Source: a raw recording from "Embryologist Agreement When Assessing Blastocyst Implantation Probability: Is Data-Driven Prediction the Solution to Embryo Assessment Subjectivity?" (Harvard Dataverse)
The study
Embryologists and a model graded time-lapse videos of human IVF embryos for implantation probability, and three embryologists gave Gardner (morphology) scores. There are no treatment or control groups. This embryo's grades and outcome are not given.

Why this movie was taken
It is one recording of many, collected as material for grading and not chosen for any particular event; it may be uneventful. It shows one living human embryo in a round culture microwell of a time-lapse incubator (EmbryoScope-type, inferred). Grey is label-free transmitted light at one focal plane; the large ring is the well wall. There are 470 frames, about 15.1 min apart with slightly uneven spacing, from 0.6 h to 118.4 h on the instrument's clock (zero inferred to be insemination). Frame 100 = 25.4 h, 200 = 50.6 h, 300 = 75.7 h, 400 = 100.7 h. No stimulus or treatment is recorded; insemination method and culture conditions are unknown. Pixel size is not recorded. A final part with no embryo in view was cut. Compressed video, shrunk to 360 px, corner labels blanked, one fixed linear contrast, no registration; abrupt whole-field changes of position, focus or brightness are probably from instrument or dish handling.

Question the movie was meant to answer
How does this embryo's appearance change over the recording, and when, as a basis for grading it?

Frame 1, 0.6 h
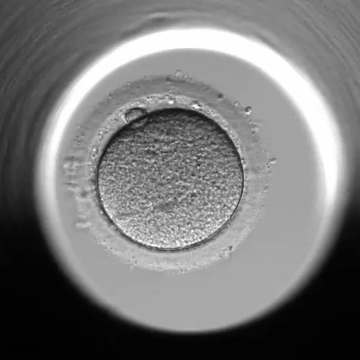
The system is a single human egg at the start of development, a large cell inside its glycoprotein coat, the zona pellucida. The fluid-filled perivitelline space separates the two, and here it holds scattered granules and one small rounded body pressed against the egg surface, most likely the first polar body. That would place the egg at metaphase II, where it waits for a sperm.

In other human embryos, sperm PLC-zeta sets off calcium oscillations that release this arrest. The egg then expels a second polar body, forms two pronuclei, and divides without growing, first on maternal stores and then on its own genome from about the 4- to 8-cell stage. Cells later compact, and by day 5 they form a blastocyst with trophectoderm, inner cell mass and a fluid cavity. The recording follows whether and when this embryo passes these steps, which is what graders use to judge implantation potential.

At 0.6 h the cell is undivided and round, with evenly granular cytoplasm, no visible pronuclei and no clear second polar body, so fertilization cannot yet be judged. Only small remnants cling to the zona; such early removal of the cumulus cells suggests sperm injection (ICSI), though the method is unrecorded.

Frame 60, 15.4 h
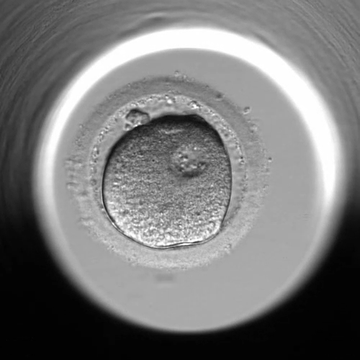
The egg has left meiotic arrest and entered interphase: a nuclear envelope now encloses chromatin as a pronucleus. It is first recognisable around 10.4 h close to the flattening side of the cell, then becomes clearer, enlarges and moves inward by 15.4 h. The small bodies inside are probably nucleolar precursors. In other human zygotes, microtubules from the sperm centrosome and dynein draw the pronuclei together; similar transport may drive this movement.

Only one pronucleus is distinct. A second may overlap it or lie out of focus, so normal two-pronuclear fertilization is not established; a single-pronucleus zygote remains possible.

The cell became about a tenth narrower, mostly by 8.1 h, widening the perivitelline space. Fluid loss and cortical contraction after activation are plausible causes. The flattening beside the pronucleus suggests local cortical remodelling. The polar body looks lumpier, probably from fragmentation, although a second polar body beside it cannot be excluded.

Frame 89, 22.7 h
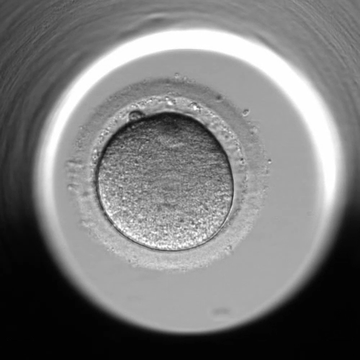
The zygote has left interphase and entered its first mitosis. The pronuclear envelopes and nucleolar precursors are distinct at 20.2 h and gone one frame later, at 20.4 h, fitting the envelope breakdown that CDK1 drives as chromosomes condense. Loss of focus is unlikely, because the cell begins to round up in the same frame.

Before this, a second pronucleus comes into view. From 15.9 to about 18 h two overlapping envelopes, each holding its own precursors, lie against each other, so fertilization with two pronuclei is now much more likely than the single pronucleus considered earlier. The pair reaches the cell centre by about 19 h and stacks almost along the viewing axis before two offset outlines show again at 20.2 h. A third pronucleus hidden behind them cannot be excluded in one focal plane.

With breakdown, the flattened sides round up and the cell becomes about 5% wider, narrowing the perivitelline space and crowding the polar body. Mitotic cortical tension probably drives the rounding, perhaps with some swelling. At 22.7 h no furrow has formed; chromosomes are presumably being assembled on a spindle, though neither can be resolved here.

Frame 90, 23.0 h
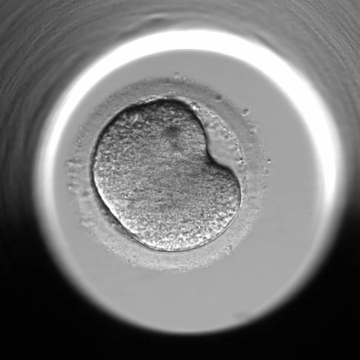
The zygote has begun cytokinesis. Within one frame interval (about 15 min), a deep furrow cuts into one side of a cell that showed none at 22.7 h, while the opposite side only flattens. That side may be furrowing later, or its furrow may lie outside this focal plane. In other animal cells, the anaphase spindle activates RhoA at the equator, and an actomyosin ring then pulls the membrane inward; a spindle lying nearer one side could make the furrow start there. Chromosome separation has presumably begun, but it cannot be seen here.

The cell also lengthens along its division axis, pressing both lobes toward the zona and leaving perivitelline fluid mainly in the cleft. The polar body is no longer distinct, probably pushed aside or hidden by the expanding lobe.

Furrowing follows envelope breakdown by roughly 2.3 to 2.8 h, which supports the earlier reading of mitotic entry. The two lobes remain broadly joined, so division is incomplete and final daughter sizes cannot yet be judged.

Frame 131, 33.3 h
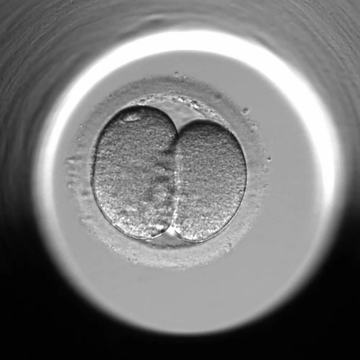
The embryo completes a regular first cleavage and settles into a two-cell interphase. At 23.2 h, one frame after the furrow appeared, a single continuous boundary already separates two similar-sized cells. The zygote has therefore divided in two, as a bipolar spindle would direct.

The new cells then deform strongly. Folds gather along their contact from 23.5 h, the cells roll over each other, and from about 24.2 to 25.2 h a crease notches the left cell, so that the embryo briefly looks three-lobed; from 25.4 h that outline is smooth again. Blastomere movement of this general kind after the first division is common in human embryos and lasts nearly 4 h on average (PMC6521525); it probably reflects a cortex still contractile after cytokinesis. An extra furrow that regressed, or a lobe that separated and fused back, could look similar, but either would have come after a clean two-cell division.

Faint rounded outlines and dots in both cells from about 27.5 to 31 h are probably re-formed nuclei, although they cannot be counted reliably. The oblique contact becomes a long, straight interface by 33.3 h, probably through adhesion, cortical relaxation and zona confinement. A small body, probably a polar body or a fragment, reappears by 24.7 h and becomes pressed against or overlapped by the left cell. Neither cell has visibly begun the next division.

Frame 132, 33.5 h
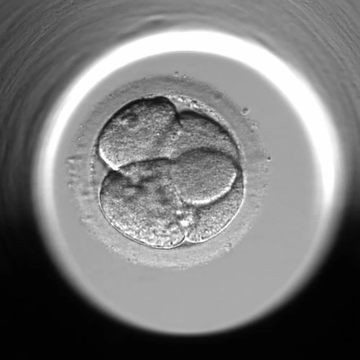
Both cells enter cytokinesis within the same roughly 15-minute interval, ending a two-cell stage that lasted about 10.3 h. The left cell, undivided at 33.3 h, is now cut across its middle into an upper and a lower cell. In the right cell's territory a sharply outlined oval lies across a larger profile, whose upper and lower parts share one continuous outer edge behind it. Such close timing implies that the two cell cycles stayed in step, probably with CDK1 activity falling in both at about the same time.

The simplest count is therefore four: one sister pair lying side by side, and a second pair stacked along the viewing axis. Division planes set at right angles to each other are common in human embryos and lead toward a tetrahedral four-cell arrangement (PMC5081708). If the upper and lower parts behind the oval were instead separate cells, the count would be five, as after a tripolar division; one focal plane cannot rule that out. Several boundaries remain faint, so separation may be incomplete, and chromosome segregation cannot be judged here.

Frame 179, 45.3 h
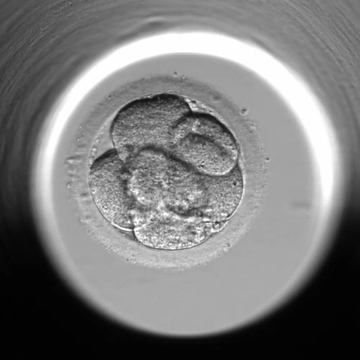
The embryo passes through a long four-cell interphase, then begins another round of cleavage. By 35.5 h the newly divided cells have rounded and settled, and they barely change until about 43 h. DNA replication and early embryonic genome activation are likely during this pause, but neither is visible. A faint round outline with small dots in the lower-left cell around 39 to 41 h is probably a nucleus with nucleolar precursors.

The oval seen at 33.5 h rounds into a large cell lying over another, whose rim shows as a second, wider arc around it. With the two left cells this makes four, in the tetrahedral packing that two perpendicular divisions would give, and it weakens the case for a fifth cell.

The four cells keep this arrangement until 44.6 h. At 44.8 h a small cell is cut off at the bottom, and by 45.3 h at least six profiles are present, including a new group at the centre. Several cells have therefore divided in quick succession, about 11 to 12 h after the previous cleavage. The large upper cell has not yet divided. Granular material near the lower cells could be fragments, and overlap prevents a firm count.

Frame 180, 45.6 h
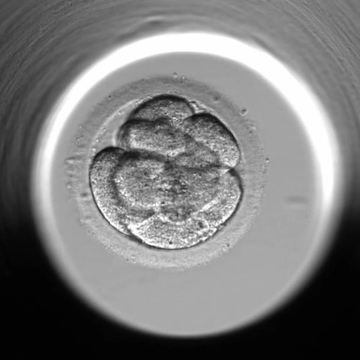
The large upper cell, undivided at 45.3 h, has now cleaved, so the third round of division nears completion. A new boundary crosses it, leaving a cap under the zona and an oval cell below. The short interval fits anaphase followed by actomyosin ring constriction, although abscission cannot be seen. This cell follows the first division of the round, seen at 44.8 h, by less than an hour. The four cell cycles have therefore stayed nearly in step, with only the small lag expected between sister lineages.

The neighbouring cells also shift. On the upper right, the nested outlines give way to one sharply bounded cell with a fainter profile extending inward, either its sister or an underlying neighbour. The central and lower cells broaden and overlap more, probably through postmitotic relaxation and crowding, while perivitelline space opens beside the divided upper cell.

About seven or eight profiles are now plausible, but overlap prevents a firm count. Eight cells near 45.6 h would be early: good-quality human blastocysts in one large series reached that stage at about 58 h on average (PMC7365527). Early timing does not by itself show normal chromosomes.

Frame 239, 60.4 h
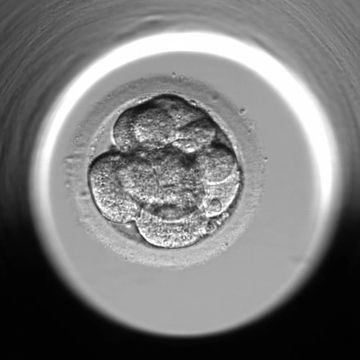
The embryo settles after its third round of cleavage and stays in interphase to the end of this stretch. By 48.1 h the crowded cells have become rounded, overlapping blastomeres, and the lower cell stands apart from its left neighbour. About eight profiles are plausible, though not countable with confidence. DNA replication and the main wave of embryonic genome activation are probably under way unseen.

The cells are not still, but they move slowly. From about 53 h the large upper-right cell gradually tucks inward behind its neighbours, and the curved boundary already present on the right side becomes clearer and shifts until, by 60.4 h, it separates two profiles there. Nothing changes abruptly from one frame to the next, as it did at each cleavage, so cells sliding past one another and adjusting their contacts explain this better than division. The interphase has lasted nearly 15 h, longer than the one before it.

Contacts look fainter in places, perhaps from strengthening cadherin adhesion, yet the deeply lobed outline shows that compaction has not occurred. Small bodies persist at the lower right, probably fragments; one sharply ringed body could instead be a vacuole or polar body.

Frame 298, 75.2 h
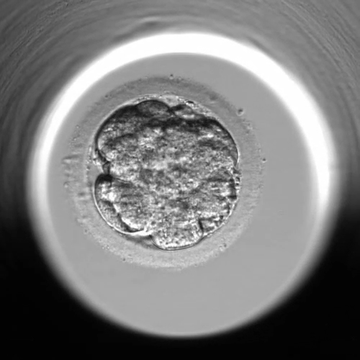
The embryo passes through another round of cleavage, then begins to compact. At 60.6 h the upper cells abruptly break into smaller profiles, and the central, bottom and left cells follow until about 63 h. This round therefore spreads over some 2.5 h, far longer than the previous one, as the cell cycles drift out of step.

From 65.4 h, inner boundaries fade, and by 67.9 to 72.7 h a broad central mass has almost no visible cell borders. In other human embryos, actomyosin contractility at cell surfaces and E-cadherin adhesion draw blastomeres together, and that probably happens here. Compaction stays partial, because five or six peripheral cells still bulge as rounded lobes separated by clefts.

From about 74.2 h the smooth mass becomes coarse and bumpy, the cleft between the two left cells closes, and new contours cross the lower-left cell. A further round of divisions, 12 to 14 h after the last, with transient loosening as cells round up, is a plausible cause; shape change or partial decompaction could look similar. No blastocyst cavity is visible, and cells cannot be counted.

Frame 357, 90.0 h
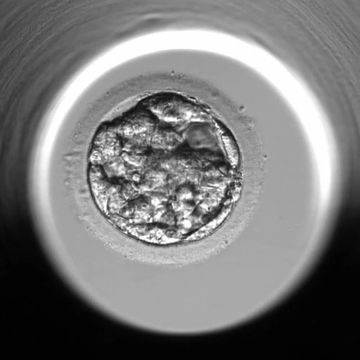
The embryo completes compaction, then apparently begins to form a blastocyst. From 76.5 to 77.7 h several peripheral cells round up and bulge, supporting the transient loosening suggested at 75.2 h, probably linked to division. By 80.2 to 82.5 h, cortical contraction and cadherin adhesion have probably drawn most cells into a smooth morula, widening the perivitelline space, while one lower-right cell remains at its edge. Small bodies on opposite flanks stay outside the mass, probably fragments or a polar body left out of compaction.

Cell outlines reappear inside from about 84 to 85 h, and cells bulge at the top and upper right until about 88 h, perhaps rounding for division or failing to stay compacted. They then flatten back, and at 88.7 to 89.0 h a smooth, granule-free space opens inside the upper-right margin. It enlarges while the embryo spreads to nearly fill the zona by 90.0 h. This is probably an early blastocoel: in other mammalian embryos, outer cells seal with tight junctions, and Na⁺/K⁺-ATPase draws water inward. A large vacuole or trapped fluid pocket remains possible. The zona has not visibly thinned, and no distinct inner cell mass is recognisable yet.

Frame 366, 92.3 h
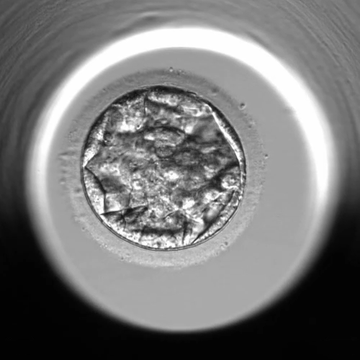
The embryo is now expanding as a blastocyst, which makes the early blastocoel proposed at 90.0 h more likely than an isolated vacuole. The remaining perivitelline gap along the upper left closes by about 91 h, and the embryo widens by roughly 7%, about a fifth to a quarter in volume if it stays spherical. Water drawn in behind a sealed epithelium probably drives this growth, since division alone adds no volume. The zona's outer edge moves less than its inner edge, so the zona is starting to thin.

Clearer pockets appear at the lower right by 90.5 h and beside the left wall from 91.0 h. By 92.3 h the first space blends into a wider, less bumpy interior, suggesting that pockets are joining. Outer cells meanwhile flatten against the zona, their rounded bulges giving way to long, straight, angular borders. These are probably trophectoderm cells stretched by cavity pressure and anchored at their junctions. Granular cells still lie across the centre, but no inner cell mass can be identified in this focal plane.

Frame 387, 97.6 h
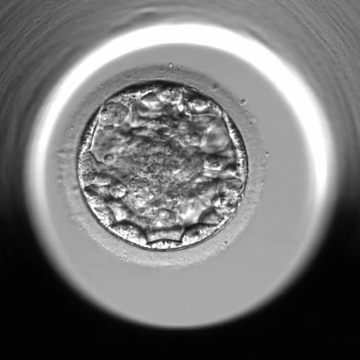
The blastocyst keeps expanding, then abruptly loses some cavity fluid and refills. From 92.3 to 95.6 h, clear spaces enlarge at the lower right and along the left flank around a granular centre, and the embryo widens by about 5%, consistent with continued ion-driven water uptake. Between 95.6 and 96.1 h these spaces shrink sharply and the diameter falls by about 7%, roughly a fifth of the volume. Thin gaps open between parts of the wall and the zona, so the embryo briefly shrinks faster than its coat can recoil. A brief junctional leak, perhaps as cells divide, or wall contraction could cause this; a focal shift alone would not explain the narrowing.

The gaps close within about half an hour, growth restarts at once, and by 97.6 h the embryo has regained nearly its former size. The wall has therefore probably resealed, although the clear spaces have not fully returned at this focal plane. The long, straight lower-right wall becomes thick and bumpy at the moment of collapse, and several shorter cells bulge inward along the bottom, probably through relaxed stretch and some division. The granular centre could be inner cell mass or trophectoderm seen face-on.

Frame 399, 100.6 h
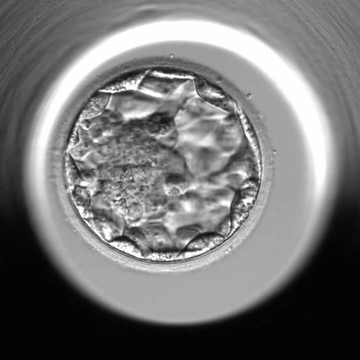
The blastocyst has resumed steady expansion, supporting the view that its wall resealed after the brief collapse. It widens by about 2 to 3% every half hour, reaching about 15% by 100.6 h. That is roughly half again its volume if it stays spherical, with no obvious pause or shrinkage. Na⁺/K⁺-ATPase in the trophectoderm is probably loading the cavity with ions, with water following through aquaporins. The zona stretches and thins by roughly a quarter.

Clear, fluid-filled space opens beneath the upper and right walls by 98.6 h, then spreads, leaving the granular cells toward the left with a sharper edge facing the fluid. This offset mass makes an inner cell mass more likely, though trophectoderm seen face-on could still contribute. A rounded body at its edge may be a cell or fragment.

The upper trophectoderm cells flatten under tension and meet at angular junctions, while several lower ones still bulge inward, so stretching is uneven.

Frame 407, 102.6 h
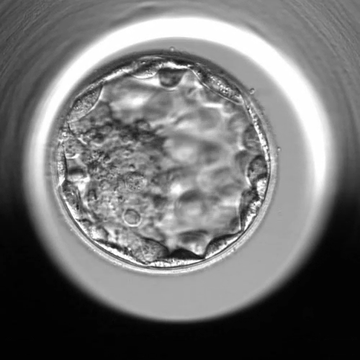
The blastocyst keeps pumping fluid into its cavity and widens by about another 8% in 2 h, roughly a quarter in volume if it stays spherical. Growth shows no clear pause, which implies that trophectoderm junctions remain sealed, and the zona thins further around it.

The granular cells gather along the left flank while fluid occupies more of the opposite side. Clear gaps and thin strands separate much of this mass from the left wall around 101.3 to 101.8 h, but by 102.3 h granular cells largely fill that region. The shift strengthens the reading of an inner cell mass, probably settling against the wall as the cavity enlarges, although rotation or a changed focal plane could contribute. The rounded body at its edge moves inward with it and is probably a cell or fragment.

Trophectoderm along the upper left flattens further, yet a cell at the top rounds inward by 102.6 h, and one broad bulge on the right wall gives way to two by 102.3 h. Mitosis is plausible for both, since epithelial cells commonly round to divide, but no chromosomes are resolved.

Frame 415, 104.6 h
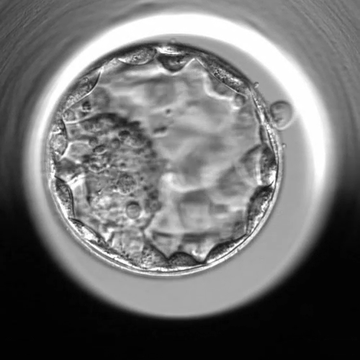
The blastocyst is probably beginning to herniate through its zona. A rounded, thin-edged body appears faintly outside the upper-right zona at 103.3 h, then enlarges in the same place to about a tenth of the embryo's diameter by 104.6 h. Growth in place favours a trophectoderm process or membrane bleb pushed out by cavity pressure over drifting debris. It may have escaped through an ICSI needle track, a hatching opening or a locally weakened zona, but no breach is visible.

The cavity keeps filling: the embryo widens by another 6 to 8%, so any opening in the zona has not caused detectable loss of fluid through the epithelium.

The granular mass gains a smoother, curved boundary facing the fluid, strengthening its reading as inner cell mass. Strands and clear gaps still separate part of it from the left wall, so the settling suggested at 102.6 h is incomplete. The top bulging cell persists, broadening without visible division, which weakens the earlier mitotic interpretation.

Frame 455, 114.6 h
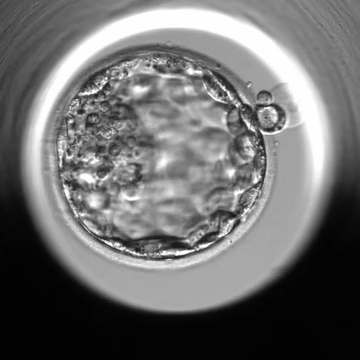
The blastocyst organises its inner cell mass, contracts once and refills, then collapses suddenly. It widens to a peak at 106.8 h, then narrows smoothly by about 7% by 108.3 h, about a fifth of its volume, with the zona recoiling against it. As it shrinks, the granular cells draw into a tight, smooth-edged mound against the left wall, completing the settling unfinished at 104.6 h and making inner cell mass the strong reading. Thin strands tether its lower edge to the trophectoderm at 107.9 to 109.6 h, then are lost from view, probably retracted. The top bulging cell flattens by 106.3 h without visible division. Renewed fluid uptake restores the size by about 111 h, followed by small dips.

At 114.1 h, within about half an hour, the embryo is 17% narrower, some two-fifths of its volume, and its lower wall stands clear of the zona. Cavity fluid probably escaped through opened junctions, or wall contraction expelled it. By 114.6 h the zona has recoiled and thickened and the embryo again touches it, still about 12% narrower than before. The inner cell mass looks looser, though focus may contribute.

Outside the zona, the rounded body gains a refractile edge by 109.6 h, and pale blebs appear around it from 110.6 h. It abuts a dark trophectoderm cell by 113.9 h, supporting herniation through a narrow opening. Bleb growth precedes collapse, so this site may have leaked, but no rupture is visible.

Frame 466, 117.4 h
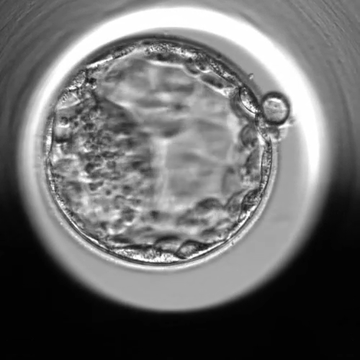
The blastocyst recovers from its collapse: the trophectoderm has probably resealed its junctions and resumed pumping ions, with water following into the cavity. The embryo widens by about a tenth by 117.4 h, roughly a third in volume if it stays spherical, and so regains most of what it lost. Recovery is interrupted once: after growing about 5% by 115.9 h, the embryo gives back 2 to 3% by 116.4 h, probably another small leak or wall contraction, then expands faster than before. The zona thins again as it stretches, and the upper trophectoderm cells flatten from lens shapes into a thin sheet, while several lower cells still bulge inward.

The inner cell mass changes from loose clusters into a broader, more continuous mass with a firmer edge toward the fluid. Its cells have probably re-adhered, though rotation or focus may contribute.

Outside the zona, the rounded body persists beside the trophectoderm without clearly enlarging, so it is not simply inflating with cavity pressure. Most earlier pale blebs are lost from view by 115.6 h, and small ones appear below it by 117.4 h. Refilling implies that any leak here was temporary; hatching has not visibly progressed.

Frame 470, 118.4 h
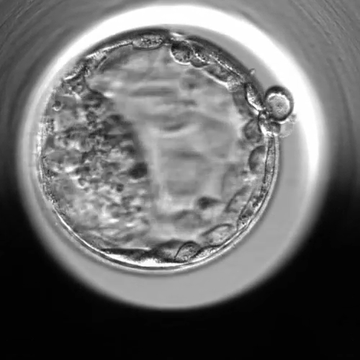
The blastocyst ends the recording still expanding, so its recovered trophectoderm remains sealed enough to hold pressure. It widens by about 4% in 1 h, roughly an eighth in volume if it stays spherical, through probable continued ion pumping and water entry, while the zona stretches further.

The inner cell mass holds a smooth, continuous edge at 117.9 to 118.1 h, supporting re-adhesion. By 118.4 h that edge steepens and lies closer to the left wall, probably as the growing cavity pulls the wall outward and spreads the mass, though focus may contribute. A dark spot at the edge from 118.1 h could be a dense or dying cell.

At the top, a long trophectoderm profile gives way by 118.1 h to a lens-shaped cell and a rounded neighbour, then a gap separates them. Division or uneven stretching could explain this.

The external body enlarges slightly and a pale bleb grows below it, beside a cell that seems to reach into the zona. This strengthens herniation, but the embryo has not hatched.

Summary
A human embryo divides without growing, then adheres into an epithelium that pumps fluid into a cavity. Here the egg formed a first visible pronucleus (about 10 h) and probably a second, distinct from 15.9 h; their envelopes broke down between 20.2 and 20.4 h. Furrowing began at 23.0 h and two similar cells were separate by 23.2 h. They deformed strongly for about two hours, then settled. Further cleavages came at 33.5 h (probably four cells), 44.8 to 45.6 h (about eight) and 60.6 to 63 h.

Cell borders faded from 65.4 h, and after brief loosening a nearly complete morula formed by 80 to 82.5 h, probably through cadherin adhesion and cortical contraction. A probable cavity opened at about 89 h. Trophectoderm then stretched as fluid entered, probably driven by ion pumping, and the zona thinned. The embryo shrank and refilled three times: abruptly at 95.6 to 96.1 h (about a fifth of its volume), gradually at 106.8 to 108.3 h (also about a fifth), and abruptly by 114.1 h (about two-fifths). A smaller dip came at 116.4 h. An inner cell mass condensed at 106 to 111 h. Probable herniation appeared from 103.3 h, and the embryo ended expanded but unhatched.

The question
The movie answers the question clearly for the main stages and their timing, but only partly as a basis for grading. The 0.6 h frame shows an undivided egg, 33.5 h the four-cell division, 75.2 h partial compaction, 102.6 h an expanding blastocyst and 118.4 h a large cavity with an offset inner cell mass. The embryo ends about 1.6 times wider than the starting egg, roughly fourfold in volume if spherical.

Regular early cleavages, close timing within each of the first three rounds, and a substantial inner cell mass with a many-celled, if uneven, trophectoderm are favourable. If the clock starts at insemination, its two-, four- and eight-cell stages and cavity all come earlier than the averages for top-grade blastocysts in one large series (about 27, 38, 58 and 104 h; PMC7365527). Repeated shrinkage is the main caution: collapse is associated with fewer euploid embryos and pregnancies (PMC10546075), although most studies there count only larger events than these. Exact cell counts and ploidy remain unresolved in one focal plane, and without grades or outcome, implantation potential cannot be judged.

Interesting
First, the new two-cell embryo briefly looked three-lobed (24.2 to 25.2 h), although a clean division had already finished. I am fairly sure that the division was regular, less sure whether the crease was surface movement after cytokinesis or a regressed extra furrow. Multi-plane imaging with membrane and actomyosin markers in consented research embryos could tell.

Second, each shrinkage was followed by refilling, so the trophectoderm apparently can reseal. The narrowing is clear; junctional leakage versus contraction is uncertain, and the slow event may differ from the two abrupt ones, when the wall pulled away from the zona. Tracer dye in the cavity, with live junction and myosin markers in mouse blastocysts, would separate them.

Third, the body outside the zona appeared and grew in one place before the second and third shrinkages, then persisted through refilling. It is probably herniating trophectoderm, perhaps through an ICSI track or assisted-hatching opening, but debris or an extruded cell remains possible. Laboratory records, focal stacks, and membrane and nuclear staining could show whether it connects to the embryo.

